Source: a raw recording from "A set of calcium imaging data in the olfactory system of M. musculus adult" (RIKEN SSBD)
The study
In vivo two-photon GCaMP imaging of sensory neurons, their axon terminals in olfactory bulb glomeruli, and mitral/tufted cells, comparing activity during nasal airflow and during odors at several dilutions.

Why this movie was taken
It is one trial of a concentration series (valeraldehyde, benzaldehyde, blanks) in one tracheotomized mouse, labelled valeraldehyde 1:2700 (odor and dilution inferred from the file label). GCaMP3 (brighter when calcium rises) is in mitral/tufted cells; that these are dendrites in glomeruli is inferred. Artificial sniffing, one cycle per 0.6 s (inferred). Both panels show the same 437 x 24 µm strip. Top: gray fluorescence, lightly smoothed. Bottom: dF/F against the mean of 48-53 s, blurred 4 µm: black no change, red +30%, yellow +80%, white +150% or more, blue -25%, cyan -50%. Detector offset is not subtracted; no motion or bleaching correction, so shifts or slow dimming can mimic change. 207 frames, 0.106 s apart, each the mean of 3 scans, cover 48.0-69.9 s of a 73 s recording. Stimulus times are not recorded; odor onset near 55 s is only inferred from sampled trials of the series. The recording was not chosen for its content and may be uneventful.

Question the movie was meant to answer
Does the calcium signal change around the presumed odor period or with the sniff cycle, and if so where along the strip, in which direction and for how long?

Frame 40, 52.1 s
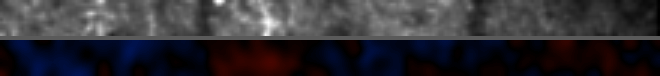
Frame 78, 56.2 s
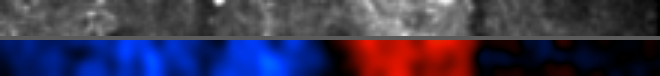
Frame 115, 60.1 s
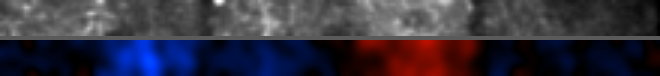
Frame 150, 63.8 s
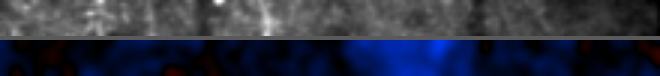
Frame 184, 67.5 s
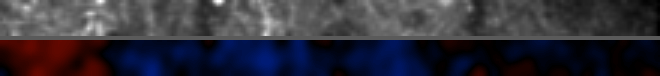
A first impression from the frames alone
Suppression of the inner far tufts does not follow the neighbour's excitation in onset or strength. Seen: the far tufts fall below their usual troughs at about 55.0-55.1 s, at or just before the ring's first large pulse at about 55.3 s. The ring's pulses then shrink from about +50% to +11-13%. The kymograph through the inner far stretch nevertheless stays low, and looks at least as low at 59-60 s as at 56-57 s. Inference: if the ring's output drove the inhibition, suppression should start after the excitation and fade with it. More likely sources are another, unimaged and less adapting glomerulus, sensory neurons inhibited by the odor, or loss of airflow-driven input. A slow inhibitory circuit or a floor on GCaMP3 at low calcium could also hide fading.

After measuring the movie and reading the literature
Silenced glomerulus stays quiet while excited neighbour fades
In one of four odor trials in one mouse, a patch of the olfactory bulb went quiet and stayed equally quiet for about six seconds while a nearby excited patch lost three quarters of its response, but in another trial the two faded together, so what silences the patch is not settled.

Mitral and tufted cells send dendrites into glomeruli that pulse with each sniff even without odor. When valeraldehyde arrives, one glomerulus (the ring) is excited and stretches beside it go quiet. The first reader said that the inner far stretch follows the ring neither in onset nor in strength.

What counts against this comes first. Flat suppression beside a clearly fading ring occurs in 1 of 4 odor trials. In benzaldehyde 1:8100 ring and suppression fade together (to 0.42 and 0.39 of their starting size). The onset half is not confirmed: at 55.0-55.1 s the stretch is only at its normal trough, and it and the ring depart in the same frame, 55.23 s. Averaging three scans could hide a difference below 0.1 s.

The strength half is real in the main movie. Over nine sniffs the ring's peak falls from 0.78 to 0.16 while the inner far stretch stays at -0.29 (first and last three sniffs both -0.287). The middle stretch, measured the same way, eases from -0.24 to -0.18, so fading can be detected. Motion and bleaching do not explain it. Gray-panel values are larger than the stored dF/F, but the shape is identical.

The cause is untested. Some evidence points away from the ring. The stretch falls in the one nominal blank, where the ring is not excited (-0.12, below all 53 overlapping non-odor windows), and least in benzaldehyde 1:300, where the ring is most excited (-0.06). Other evidence does not. A saturating ring model with memory fits the main movie as well as an odor-on box. Over all five movies the two fit about equally and poorly (R2 0.46 and 0.50), and depth is not significantly related to ring excitation (rho +0.50, p 0.39, n = 5). Odors differ, and the blank is not clean: the far left stretch brightens by about 23%, suggesting trace odor or an air change. A calcium-indicator floor may also flatten the trace, since the sniff rhythm nearly vanishes (0.109 to 0.021).

I put about even odds on a source other than the ring: lost airflow-driven input or unimaged glomeruli. Glutamate imaging in the nearest paper opened favours reduced excitation in suppressed tufts generally (PMC8059884); a preprint finds suppression growing with excitation on average but cites a study in which its amount was poorly predicted (PMC11908152). What is left as new is one sniff-by-sniff example. The probable source, Iwata et al. 2017, could not be opened. Repeats with valve times, a clean blank and glutamate imaging here would decide.

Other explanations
1. Ring-driven inhibition, saturating, with memory (0.25). For: fits the main movie (R2 0.93-0.95; fitted memory 1.2-3.9 s, Hill 6-8); benzaldehyde 1:8100 fades with the ring. Against: no ring excitation in the blank; weakest suppression in 1:300; joint fit has R2 -1.51 in 1:300 and its memory runs to the 8 s bound. Memoryless form: ring pulses of 0.16 come with IF -0.03 before odor and -0.27 late in odor.

2. Slow linear inhibition (below 0.05): R2 0.73.

3. Ring plus far left stretch together (0.05): adding L does not improve the joint fit (R2 0.46); L alone 0.15.

4. GCaMP3 floor hiding fading (0.3 that it flattens the main trace in part; compatible with every cause, including the ring). For: almost no residual pulse; ring and L also bottom near -0.3. Against: partial escape near 57.7 s and deepening at 59-60 s. Not excluded.

5. Air or valve change, or trace odor, as main cause (0.15). For: the blank falls; mean IF z over five movies is already -1.7 at 54.91-55.12 s. Against: valeraldehyde is over twice as deep.

6. Motion, focus, bleaching (below 0.03).

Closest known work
Nearest opened: PMC8059884, dual glutamate/calcium imaging of mouse mitral/tufted tufts. Same: suppressed tufts, mostly with reduced excitatory drive, and no widespread inhibition around excited glomeruli. Left as new: one example comparing a suppressed stretch sniff by sniff with an adapting neighbour; I did not find that in the passages read.

PMC11908152 (opened): awake mice, suppression grows with excitation in 18 of 27 preparation-odor pairs (opposite on average); it states that Economo et al. 2016 found excitation poorly predictive of the amount of suppression.

Economo et al. 2016, PMC6474342: not in the open collection; known only through PMC11908152; probably closest to the claim.

PMC13116878 (opened): airflow-driven basal glomerular activity and graded odor decreases from it.

PMC7335155 (opened): inhibitory odor responses of sensory neurons in vivo, more easily seen in glomeruli.

PMC3610170 (opened): tuft imaging; nothing on this comparison in the passages read.

PMC6367436 (abstract only): strong lateral inhibition scarce, from few unorganized glomeruli.

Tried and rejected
Early onset at 55.0-55.1 s: rejected in the main movie; the rule gave no IF onset in the three benzaldehyde trials, so latency cannot be compared. Slow linear and memoryless ring models: disfavoured. Saturating ring model: not rejected within the main movie; jointly over five movies about equal to a fixed-depth box. My first reading, that other trials clearly exclude the ring, is withdrawn: trial-level correlations are not significant and benzaldehyde 1:8100 fades in proportion. Ring+L joint model: no gain. Floor: not excluded. Motion: rejected. Not pursued: pooled early IF drift and L's brief fall at about 54.9-56.6 s.

